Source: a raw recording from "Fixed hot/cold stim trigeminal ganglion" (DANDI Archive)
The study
The authors use two-photon calcium imaging in larval zebrafish while flowing water is warmed and cooled in a fixed sequence, and ask how somatosensory neurons of the head respond to hot and cold. The study description also names the lateral hypothalamus.

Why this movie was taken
It is one of many recordings, with several planes per fish, each with its own run. This is plane index 3 of fish 79, 5 days post fertilisation, nac -/-; Elavl3-H2B:GCaMP6s, aimed at the trigeminal ganglion; neighbouring brain and ganglia may be in the field, and nothing is labelled. The indicator is in neuronal nuclei and brightens as calcium rises. 'vglut' in the file name may mean a second label. Single panel, 198 frames of 5.4 s (13 raw frames averaged), 0-1073 s; 0.434 µm per pixel; smoothed, fixed contrast, no motion or bleaching correction. Brief events are blurred, and sideways or depth shifts can mimic activity. Water temperature: 25 °C at 0 s, 19 at 78, 25.7 at 116, 31 at 175, 29 at 196, 34 at 227, about 32 until 322, 18.7 at 416, 18.2 at 498, about 25 from 544 to 628, 32.3 from 664 to 736, 25.6 at 809, 18.5 at 923, 18.2 at 971, 28.8 at 1023, 25.4 at 1053, 31.1 at 1073.

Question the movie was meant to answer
Does nuclear fluorescence change with water temperature, and if so in which cells and when?

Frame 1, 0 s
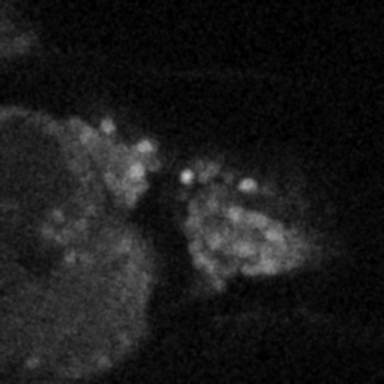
Somatosensory neurons of the head have their cell bodies in the trigeminal ganglion, just outside the brain. Each sends a peripheral axon into the skin and a central axon into the hindbrain. From other work, larval zebrafish trigeminal neurons include cells that respond to noxious heat above 37 °C. Many express the irritant receptor Trpa1b, but their heat response survives its loss and is attributed to other transducers such as Trpv1 [PMC12633415]. This movie stays below 34 °C, so milder warmth may use other sensors; which cells respond to cooling is less settled. Thermal gating of channels in the skin would depolarise the ending, and spikes reaching the soma would admit calcium. H2B-GCaMP6s reports that calcium after it spreads into the nucleus, so signals should rise and decay over seconds, and tonic firing should show better than single spikes.

Here, compact groups of neuronal nuclei lie outside a large rounded territory, probably brain, where dim expanses may be neuropil or weakly labelled cells. The lateral oval cluster, and the smaller one against the brain margin, could each be ganglion; their identity cannot be settled from this plane.

At 25 °C, before the first cooling, most nuclei in the oval cluster are moderately and unevenly bright, while a few isolated nuclei along the upper edge stand out. Those may be tonically active at this temperature, or simply carry more indicator; one frame cannot separate these. The first test is cooling to 19 °C, then warming to 31 and 34 °C.

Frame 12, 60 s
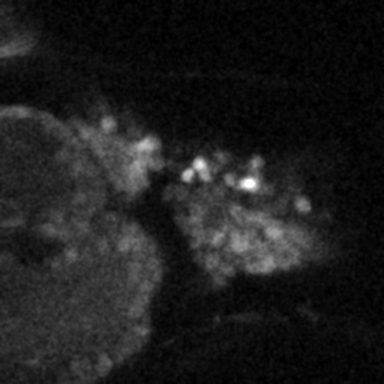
A small set of neurons along the upper edge of the oval cluster raises its nuclear calcium as the water cools from 25 °C toward 19 °C, the pattern expected of cold-activated sensory neurons. The outer bright nucleus climbs from about 22 s to become the brightest cell. By 49-60 s, a nucleus beside the inner bright one has clearly lit up, followed by dimmer nuclei nearby and farther out along the edge. This staggered recruitment probably reflects different cooling thresholds, or skin endings that cool at different rates, plus slow nuclear calcium accumulation.

Most nuclei in the oval cluster show no comparable rise, which argues against a general effect of temperature on the indicator. The tissue shifted between 0 and 11 s, so changes across that step are unreliable, but its outline then stays fairly steady while the edge cells brighten. Spontaneous or flow-evoked firing remains possible; cold cells should fade on rewarming and return at the next cooling.

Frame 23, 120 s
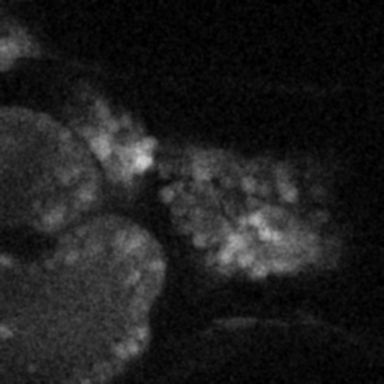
The cold-activated neurons along the upper edge of the oval cluster reach their strongest response near the coldest water, then shut off on rewarming, as the earlier note predicted. At 71 s, shortly before the 19 °C minimum, more edge nuclei are bright. They remain bright at 82 s, weaken by 87 s and are nearly back to the background of the cluster by 98 s. The tissue outline at 98 s closely matches that at 60 s, so this loss is probably real calcium clearance. The water should then still be below 25 °C, so these cells probably respond to falling temperature as well as to absolute cold, with warming silencing them.

A nucleus in the smaller cluster beside the brain peaks later, at 82-87 s, perhaps with a colder threshold or slower input.

By 109-120 s the plane has shifted in depth: the brain lobes change shape and different nuclei appear. The brighter lower oval cluster therefore cannot yet be called a warm response.

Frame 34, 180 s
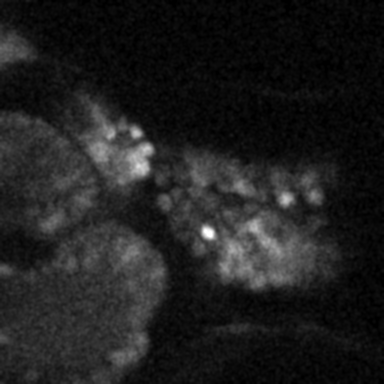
Warming to 31 °C now coincides with the lighting up of a few scattered neurons, the pattern expected of heat-sensitive cells. The clearest lies in the oval cluster, near its brain-facing margin: it is indistinct at 120-131 s, when the plane was at a broadly similar depth, bright by 169 s and the brightest cell at 174-180 s, just after the water reaches 31 °C. A dimmer neighbour remains recognisable beside it, so this is probably calcium entry and not a cell moving into focus. Heat-gated channels in its skin ending could drive the firing, but the channel cannot be identified here.

Two outer nuclei near the upper edge also brighten by 180 s, one already rising at 169 s, and discrete nuclei appear along the rim of the smaller cluster. These are less certain, because the plane moves far in depth between 158 and 180 s. It had also moved during the previous rewarming, at 109-136 s, so warming itself may displace the tissue or optics. A different nucleus, in the middle of the oval cluster, is bright at 153-163 s, at 28-30 °C and before most of that shift, which makes it a better early warming candidate; its loss by 169 s comes with the depth change and cannot be timed.

The lower oval cluster does not brighten progressively with warming, which argues against a general warm response there. The test is 34 °C at 227 s.

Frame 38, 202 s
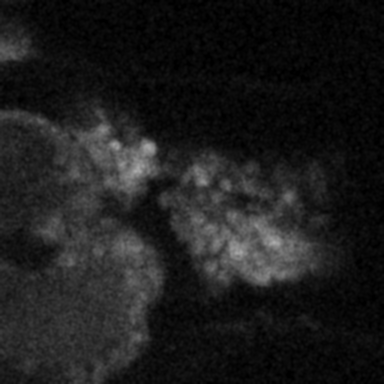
The heat-activated neuron in the oval cluster switches off almost as soon as the water stops warming. Its nuclear calcium drops sharply by 185 s and nears that of its surroundings by 191 s, while the dimmer neighbour stays in view, so the cell has probably stopped firing rather than left the plane. The water falls only from 31 to about 29 °C over this period. The neuron may therefore have a threshold near 30-31 °C, or respond mainly to rising temperature and adapt quickly.

Other cells differ in timing. Of the two outer neurons, the outermost fades by about 191 s, but its partner stays bright through 196 s, suggesting more sustained firing. In the smaller cluster, a neuron at the tip facing the oval cluster brightens at 191 s and peaks at 196 s, during the slight cooling. This could be a cooling response, a delayed warm response or spontaneous firing.

At 202 s the focal depth shifts, so the simultaneous dimming and newly visible nuclei cannot be read as activity.

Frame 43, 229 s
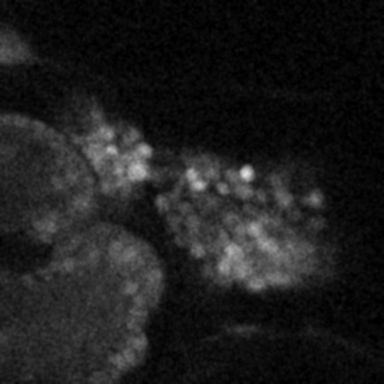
Warming from 29 to 34 °C recruits more of the ganglion's neurons than the 31 °C step did, and in sequence, as expected if heat-sensitive cells differ in threshold or adaptation. A neuron in the middle of the oval cluster lights up abruptly at 212 s, near 32 °C, and is already fading by 218 s while the water is still warming. It lies where a nucleus was bright at 153-163 s, with the plane back at a similar depth, so it is probably the same cell firing phasically to each warming. The neuron that dominated at 169-180 s stays dim even at 34 °C, although the plane at 229 s is near its earlier depth. That weakens the idea that it has a simple heat threshold near 30-31 °C.

Two neurons on the upper edge follow: the brain-facing one jumps at 218 s, peaks at 223 s and drops by 229 s, while its outer partner, faint at 212 s, builds more slowly and stays bright through 229 s. Both lie where cold-activated neurons fired in the first cooling, so single cells there may respond to both directions of change. A neuron at the upper end of the smaller cluster also rises from 207 to 218 s, then dims; another beside it stays raised from about 202 s.

The rises up to 218 s came with a fairly stable outline, so they probably reflect calcium. The depth changes by 223 s, making later losses and the newly bright nucleus in the smaller cluster less certain. Most lower nuclei still show no shared warm response.

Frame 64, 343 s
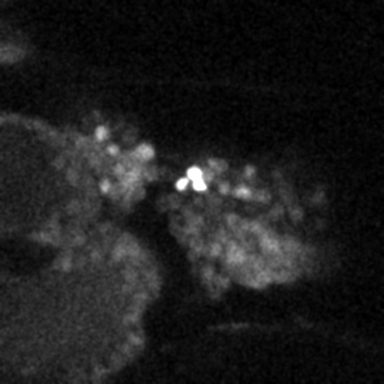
Three adjacent neurons at the brain-facing end of the oval cluster's upper edge fire through the warm hold and then strongly as the water cools, so they are not simple cold detectors. They come on one after another from 245-261 s and stay well above resting level, with fluctuations, while the water drifts only from about 33 to 32 °C. At 305 s all three are modestly bright; the middle one is intense again by 310-316 s, before cooling starts at 322 s. The other two join by 327-332 s and all three are intense by 343 s, near 29 °C. The outline is closely matched from 305 to 343 s, so this is calcium entry and not a depth shift. They may be active at steady warmth and be driven again by falling temperature, or be sensitive enough to follow the slow fall from 34 °C. The middle one lies where the brain-facing neuron fired at 223 s, so calling that cell heat-sensitive captures only part of its tuning. A few dimmer neurons farther along the edge follow during the ramp.

In the smaller cluster, two small nuclei nearer the brain stay bright through the hold, one throughout from 229 s and the other from about 256 s, both still raised at 343 s. Their steady signals are what tonic warm receptors would give, in contrast to the phasic cells in the middle of the oval cluster.

The outer edge neuron stays bright to 251 s, consistent with sustained heat firing, but its loss by 267 s coincides with a depth change. The deeper oval cluster shows no shared response.

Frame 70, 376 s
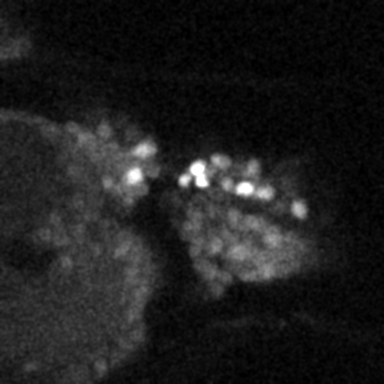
Cooling now hands activity from warm-active neurons to a growing cold population, as expected if the cells divide the temperature range between them. The water falls from about 29 to 24 °C. Along the upper edge of the oval cluster, one neuron climbs steadily and is intense by 359-365 s; its outer neighbour follows, and the farthest neuron emerges at 359 s and is bright by 370-376 s. A neuron in the smaller cluster also rises from about 359 s, again later than the first cold cells, as one there did during the first cooling.

Meanwhile the two neurons of the smaller cluster that had stayed bright through the 32 °C hold lose their signal: one is roughly halfway down by 359 s, near 27 °C, and close to background by 376 s; the other weakens from 370 s, near 25 °C. The ganglion's outline hardly changes up to 360 s, so at least the first loss is probably calcium falling as tonic warm firing stops.

Within the early trio, the most brain-facing neuron weakens by 359 s, while its partners remain intense, and then recovers by 376 s. Its dip suggests fluctuating drive and not simple adaptation; display saturation could hide similar changes in its partners.

The separate onsets along the edge favour calcium entry over drift. The deeper oval cluster still lacks a shared cooling response.

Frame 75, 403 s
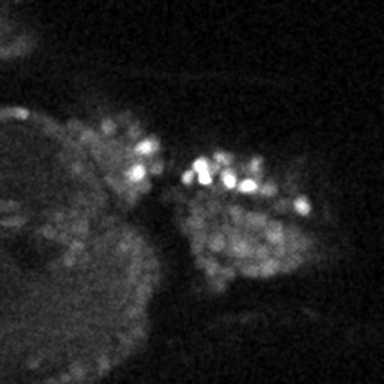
The cold-activated population keeps reshuffling as the water cools from about 24 toward 20 °C: one neuron joins while another drops out. Between the early trio and the intense upper-edge neuron, a previously dim cell climbs from 381 s, is bright by 387 s and intense by 392 s, then stays so through 403 s. This suggests a threshold near 23-24 °C. The outer neighbour of the intense neuron, active at 376 s, fades by 387 s and stays low although cooling continues, so it probably adapts or prefers milder cooling. The cells on either side keep their positions and brightness, which makes depth drift a weak explanation for these opposite changes.

The two intense trio neurons and the farthest edge neuron sustain their signals, as expected of tonic cold firing. In the smaller cluster, the upper neuron brightens by 387 s beside its already active partner.

A brain nucleus brightens at 392-398 s and dims by 403 s; this could be central activity, but brain structures shift there. The deeper oval cluster still shows no shared response.

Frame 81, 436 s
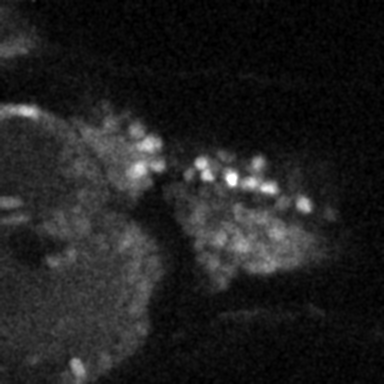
Once cooling gives way to a steady 18-19 °C, many cold-activated neurons begin to adapt while others keep firing, separating sensitivity to falling temperature from sensitivity to cold itself. All three trio neurons fade gradually, the most brain-facing one most completely, and the intense upper-edge neuron weakens by 425-430 s. Inactivation of transduction channels or spike adaptation could account for this. The cell recruited near 390 s remains intense, and the farthest edge neuron also stays bright, as expected of tonic cold reporting.

The outer neighbour of the fading upper-edge neuron brightens again from 414-419 s and becomes brighter than it by 436 s. If it is the same cell, the earlier suggestion that it simply adapts or prefers milder cooling looks wrong.

In the smaller cluster, the two bright neurons decline as dimmer neighbours become clearer. The deep oval cluster keeps nearly the same outline from 403 to 436 s, so the opposite changes among neighbouring edge cells are probably calcium. The brain shifts more, which leaves a newly visible bright nucleus at its lower margin uncertain. The deeper oval cluster remains without a shared cold response.

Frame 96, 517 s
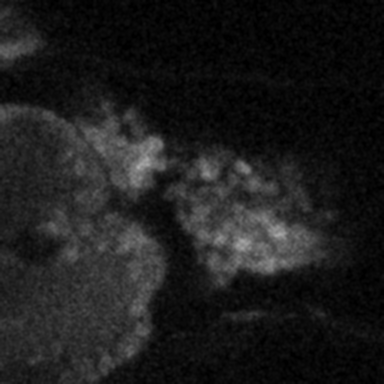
Prolonged cold silences most of the cold-activated neurons, so the population mainly reports recent cooling and only a few cells keep signalling steady cold. With the water held near 18 °C, the trio fades to near background by 463 s. The neuron recruited near 390 s and the farthest edge neuron weaken by 463 s and are dim by 479-490 s. The earlier view of these two as tonic cold reporters now looks wrong: they adapt over about a minute.

The upper-edge neuron that had weakened by 430 s proves the most persistent, staying clearly bright through 501 s, while its outer neighbour and the cell above it fade sooner. The deeper cluster keeps its brightness and outline, so neither bleaching nor drift readily explains these losses.

The persistent neuron then falls by about half from 501 to 512 s and is at background by 517 s, although the water has warmed only from 18.5 to about 20.7 °C. The plane has hardly moved, so this is a real loss: slight rewarming silences a cold-maintained cell, as it does mammalian cold endings [PMC4591370]. At 517 s a nucleus above the edge begins to brighten.

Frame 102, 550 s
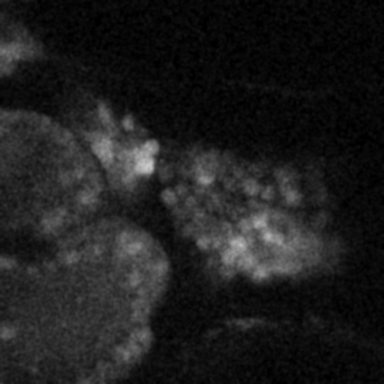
Rewarming from the cold activates a neuron on the upper edge of the oval cluster while the water is still cool, near 21-23 °C. Its nuclear calcium begins to rise at 517 s, jumps at 523 s and peaks at 528 s, with neighbouring tissue nearly unchanged, so it did not merely drift into view. This suggests sensitivity to rising temperature and not to absolute heat, although a rebound after cold or spontaneous firing is possible. A brain-facing neighbour rises more modestly at 523 s and stays raised to 534 s.

The main responder weakens slightly by 534 s and is dim by 539 s as the water nears 25 °C, consistent with a phasic response. A depth change growing from 534 s makes its complete loss by 545 s unreliable.

A nucleus on the side of the smaller cluster facing the oval cluster brightens from 534 to 545 s and stays bright at 550 s. It did the same at 109-136 s, during the first rewarming's depth shift, and again at 169-191 s, so it is probably a nucleus carried into focus by that movement and not a warming response. The earlier cold-activated edge neurons show no clear reactivation.

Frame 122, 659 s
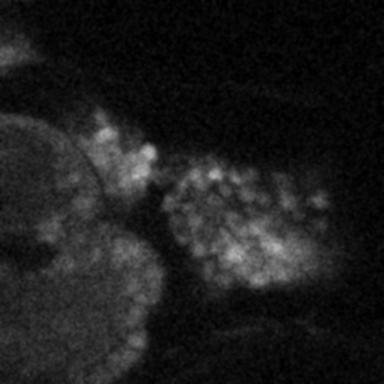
At a steady 25 °C the ganglion falls largely quiet, as expected if most of its thermosensory neurons signal temperature change and adapt. From about 590 to 643 s the plane closely matches the one seen in the cold, yet the upper-edge neurons stay at resting brightness, so their earlier cold signals were calcium and not focus. The bright nucleus on the facing side of the smaller cluster fades by about 590-600 s as the plane drifts back, which fits a focus effect better than a transient response.

Brief events still occur. At 556 s a nucleus at the lower edge of the smaller cluster flashes in a single frame together with a brain-facing oval-cluster neuron and several dimmer nuclei, and an outer oval-cluster neuron peaks at 566 s. All fall within the hold, so they are probably spontaneous, or driven by touch, flow or the fish's own movement, a reminder that single events are weak evidence of temperature tuning.

Early warming, near 29 °C at 643 s, recruits no obvious group, and the phasic neuron in the middle of the oval cluster stays dim up to 654 s although its plane is in view. A neuron at the upper end of the smaller cluster rises at 654 s, near 31 °C, just before the plane moves, close to where one rose at 218 s; it is the best warm candidate. By 659 s several upper-edge neurons and a far outer one are also visible, but many nuclei sharpen together as depth shifts, so they are much weaker evidence.

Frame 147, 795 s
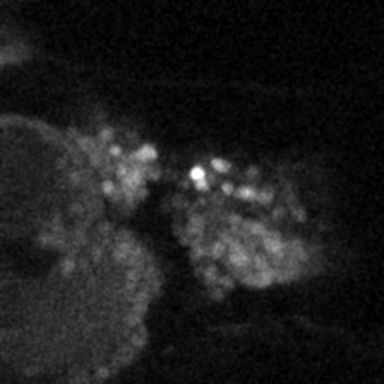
Warm-hold firing and then cooling from about 32 to 27 °C again drive the upper edge of the oval cluster, so the earlier pattern is repeatable and not purely a response to cooling. The upper-edge neurons visible at 659 s are dim by 681 s, but the plane shifted then, so that loss says little about firing.

Two brain-facing neurons reappear from about 692-708 s and are intense by 719-730 s, while the water is listed as a flat 32.3 °C. They lie where two of the trio fired in the first warm hold. The plane was drifting back as they appeared, which blurs their onset, but they brighten further when it changes little. Two small nuclei in the smaller cluster, at the places of the pair active in the first hold, also stay bright from about 692 s, as expected of tonic warm receptors; one has weakened by about a third by 795 s.

As cooling begins at 736 s, an outer pair on the edge climbs from about 741 s to a peak at 773 s and weakens by 795 s. The most brain-facing neuron shuts off by 768 s, near 30 °C, as a cell beside its partner lights up; the partner dips, then is intense again by 795 s. Neurons farther along follow, near 27-29 °C. Such staggered timing fits differing thresholds and adaptation, with some depth drift. The deeper cluster shows no shared rise.

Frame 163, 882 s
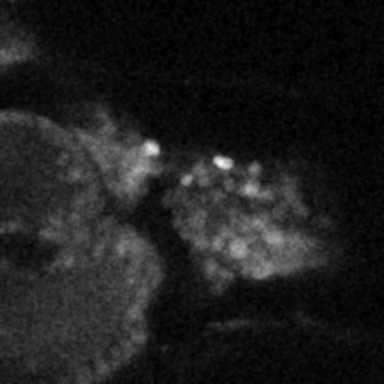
The ganglion falls quiet near 25 °C and partly re-engages when cooling resumes, as expected of neurons that follow falling temperature and adapt when it stabilises. In the smaller cluster, the two neurons that had stayed bright through the 32 °C hold lose most of their signal between 795 and 817 s, as the water passes about 27 to 25.5 °C, close to the temperatures at which the pair faded in the previous cooling; the outline changes only slowly, so this is probably warm firing ending. In the oval cluster, the intense brain-facing neuron weakens from 812 s and is near background by 839 s, and most other active upper-edge cells fade by 855 s, while the water drifts only from 25.6 to 24.5 °C between 809 and 867 s.

Cooling then resumes, and within about 5-10 s one upper-edge nucleus, or a tightly apposed pair, jumps from faint at 866 s to bright at 872 s and intense at 877-882 s. It lies where the outer pair fired at 741-795 s. A neuron farther along and one at the smaller cluster's tip also brighten, as does a brain-facing cell beside the position of the formerly intense neuron, which stays dim. That cell may prefer warmer water or remain adapted, while its neighbours take over the cooler range.

The outline is almost unchanged from 866 to 882 s, favouring calcium entry. The deeper cluster shows no broad cooling response.

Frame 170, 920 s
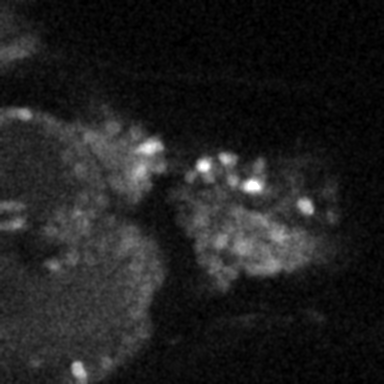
Renewed cooling toward 18.5 °C brings the cold-sensitive population back one neuron at a time, as expected if its cells differ in threshold and adaptation. The farther upper-edge neuron already rising at 882 s climbs steadily and is intense by about 899-920 s. A far outer neuron emerges at 893 s and stays bright from 904 s, while a brain-facing one appears at 893 s, flares at 899 s and becomes steadily intense by 915-920 s, near the coldest water. These separate rises suggest accumulating nuclear calcium from sustained firing. The main edge cells sit where cold-activated cells fired in the first and second coolings, with the plane at nearly the same depth, so they are probably the same neurons responding each time.

The frame at 899 s differs: nuclei in the brain, one in the deeper oval cluster and the brain-facing edge cells brighten together for about 5 s. Such a shared flash probably reflects a movement, touch or arousal event and not the steady cooling.

The nucleus or pair that was intense at 882 s is dim by 888 s, with its neighbours still in view. It probably fired a brief burst, so my suggestion that it was taking over the cooler range was premature; it recovers partly at 915-920 s.

Brain structures change from about 910 s, so the second bright cell in the smaller cluster and the nucleus at the brain's lower margin remain uncertain, although a nucleus also appeared there during the previous cold. The deeper cluster still shows no sustained shared rise.

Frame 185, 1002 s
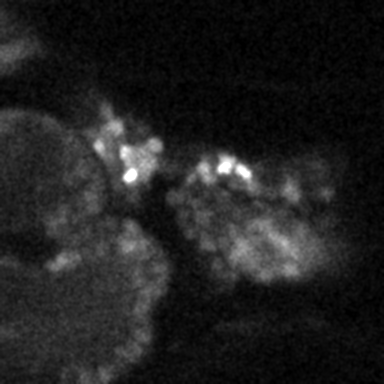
The cold-activated neurons adapt again during the 18 °C hold, and rewarming then switches on a different set. The brain-facing neuron intense at 920 s is already near background by 937 s. The farther upper-edge neuron declines more slowly, weakening by 948 s and dim by 975 s, while the far outer one lasts until about 959 s. The deeper cluster changes little over this time, so reduced firing is more likely than focus loss. Against this trend, the cell at the brain-facing end of the edge climbs from 948 to 975 s, then weakens by 991 s as the water rewarms, as expected of a slow or tonic cold responder.

An upper-edge neuron at the position of the one active at 523-534 s also creeps up from about 959 s, still in steady cold, and jumps at 997 s, near 25.5 °C, before the plane moves. Its repeat makes it the most convincing rewarming-activated cell, although the early creep suggests that recovery from prolonged cold contributes. A nucleus at the lower edge of the smaller cluster rises at 991-997 s too.

At 1002 s, near 27 °C, these two are intense, and many other nuclei in both clusters brighten in the same frame as the brain and oval cluster change shape. That broad flash, like those at 556 and 899 s, may be a movement or arousal event, and the depth jump could have brought some cells into view, so it is not a clean thermal response.

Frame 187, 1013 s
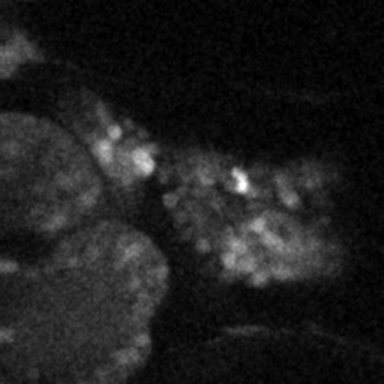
One warming-active neuron on the oval cluster's upper edge keeps its nuclear calcium high as the water climbs from about 27 °C to nearly 29 °C and levels off. It stays the brightest cell at 1008 s and by 1013 s looks two-lobed, so a second, tightly apposed nucleus may have joined it or come into focus. Firing that outlasts most of the rise fits a warming-sensitive cell, and heat-gated channels in its skin ending are a possible drive.

Its intense brain-facing neighbour and the bright neuron at the lower edge of the smaller cluster lose most of their signal by 1008 s, within one frame. Brief bursts in the shared event at 1002 s could end this way, but slow nuclear calcium clearance makes so abrupt a loss suspect. The brain lobes change shape and lower oval-cluster nuclei sharpen together, so a depth shift is at least as likely.

In the smaller cluster, a nucleus on the side facing the oval cluster brightens from 1008 to 1013 s. The same nucleus sharpened in the depth shifts of the earlier warmings, including at 539-572 s in water already near 25 °C, so it is better explained by focus than by heat. The deeper cluster's sharper nuclei are not evidence of heat activation either.

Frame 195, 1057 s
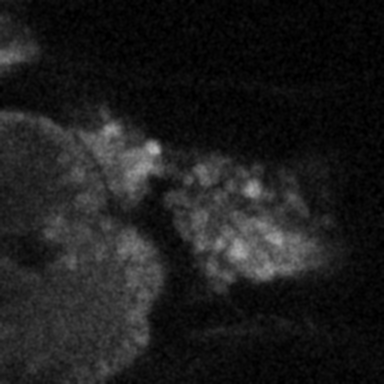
The warming-active neuron switches off as the water turns from warming to cooling, and different neurons light up in its place. The two-lobed upper-edge signal, still intense at 1019 s, weakens by 1029 s and is nearly gone by 1035 s, after the 28.8 °C peak at 1023 s. The cluster outline holds until 1046 s, so this is probably calcium clearance after firing stopped.

Meanwhile a neuron at the upper end of the smaller cluster, already raised at 1002-1008 s, builds through 1019-1024 s while the water is still at its warmest, becomes intense by 1029 s and stays so through 1046 s. That early rise makes a slow warming response, accumulating in the nucleus, at least as likely as sensitivity to falling temperature. The dim outer neighbour of the fading pair is different: it rises by 1040 s and is brightest at 1046-1051 s, near the 25.4 °C low, as expected of a cooling-sensitive cell.

Both are weaker by 1057 s, as expected of the edge neuron if rewarming silences it. However, brain and ganglion change shape from 1051 s, so a depth shift may explain those losses and the newly visible deeper nuclei.

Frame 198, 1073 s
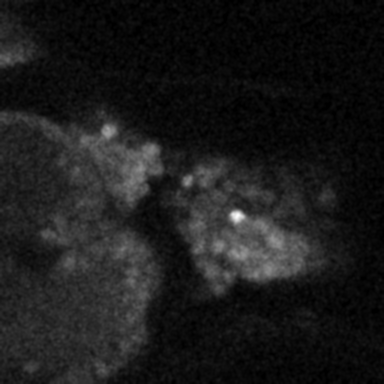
Fast rewarming from 25 °C to about 31 °C activates a neuron inside the oval cluster, as expected of a heat-sensitive cell. It is only weakly raised at 1062 s, stands out at 1068 s, near 29 °C, and is the brightest cell at 1073 s. Nearby deeper nuclei stay recognisable without brightening, and the outline is stable from 1062 s, so calcium entry is more likely than a focus change. It lies where a neuron fired at 153-163 s, near 28-30 °C, and at 212-218 s, near 32-33 °C, with the plane close to the same depth, so it is probably one cell responding to three of the warmings. It is not the neuron that was brightest at 180 s, which lies nearer the brain.

The upper-edge neuron from the 25.4 °C low is almost lost by 1062 s, fitting silencing by warming, although depth was still shifting. The smaller cluster's tip neuron fades more gradually. A nucleus at the upper end of that cluster, beside the one bright at 1040 s and close to where warming responses appeared at 218 and 654 s, is bright again at 1073 s, as a small brain-facing neuron of the oval cluster also brightens; both could be warming responses, with one frame's support here.

Overall, temperature changes recruit a minority of neurons, with cooling responses the most reproducible and a few cells repeating their warm responses; most of the cluster shows no shared response.

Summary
Somatosensory neurons carry skin signals to the hindbrain. Firing admits calcium at the soma, which the nuclear indicator reports with a lag. In this plane, temperature engaged a minority of neurons, mostly along the upper edge of the oval cluster and in the smaller cluster beside the brain. Cooling recruited edge neurons one after another at 22-82 s, 327-403 s, 741-795 s and 872-920 s. Signals fell on rewarming (87-98 s) or faded during held cold (about 425-490 s and 937-975 s), so many cells report falling temperature and then adapt; one stayed bright to 501 s and was silenced by 1-2 °C of rewarming. Warmth had two kinds of effect. A brain-facing edge trio (two of them in the second hold) and two small nuclei of the smaller cluster were bright through much of both 32 °C holds (about 245-343 s and 700-790 s). Other cells fired briefly during warming, at 153-180 s, 212-229 s, 523-534 s, 654 s, 997-1029 s and 1068-1073 s. Three single-frame flashes involved many nuclei at once (556, 899 and 1002 s), probably movement or arousal events. Most deeper oval-cluster neurons showed no shared response. Thermally gated channels in skin endings could drive these signals, but the movie does not show them.

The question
Yes, in a minority of neurons. Cooling gives the best evidence: the same upper-edge positions brighten in each descent to about 18-19 °C, when the plane returns to nearly the same depth, and stay dark at 25 °C (about 590-643 s) although that depth is still in view. Individual cold neurons can therefore probably be followed across cycles. Among warm responses, the two tonic nuclei of the smaller cluster are the firmest: they recur in both holds and fade as the water cools past about 27-23 °C. A phasic neuron inside the oval cluster repeats at 153-163, 212-218 and 1068-1073 s, but not by 654 s. The main caution is that depth is tied to the stimulus: every warming displaces the plane (109-136, 169-196, 218-261, 539-583, from 659, and 1002-1051 s). The same excursions occur in another plane of this fish and in another fish. Nuclei that sharpen only then, such as one on the facing side of the smaller cluster, are focus effects and not warm cells. Ganglion identity is unconfirmed.

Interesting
1. Thermally responsive neurons concentrate along the upper edge and in the smaller cluster, while the deeper oval cluster stays mostly quiet. The deeper cells may be mechanosensory, innervate other skin, or belong to another ganglion. The regional difference is fairly sure; its meaning is not. Trigeminal markers, axon tracing, and touch and thermal stimuli in registered volumes would test this.

2. The brain-facing edge trio is active in steady 32 °C water, before cooling begins (310-321 s; 708-735 s for two of them), and again during descents to 18-19 °C, so the cells are neither plain heat nor plain cold detectors. In mammals, cold endings often fire at resting skin temperature, speed up on cooling and fall silent on warming [PMC4591370]; these cells might be similar, with dynamic and static drives over a wide range. Confidence is moderate, because skin temperature is unmeasured. Steps and ramps of different rates from several baselines, with depth correction, would separate rate, threshold and adaptation.

3. One upper-edge neuron fires on both rewarmings from long cold (523-534 s, from about 21 °C, and 997-1008 s), but not after the brief first cold, and the second time it begins creeping up in the hold. This suggests rising-temperature detection or rebound from prolonged cold, not a heat threshold. Confidence is moderate: two repeats at one position, the second overlapping a shared flash. Rewarming from several cold durations, with constant-temperature flow controls, would distinguish these.

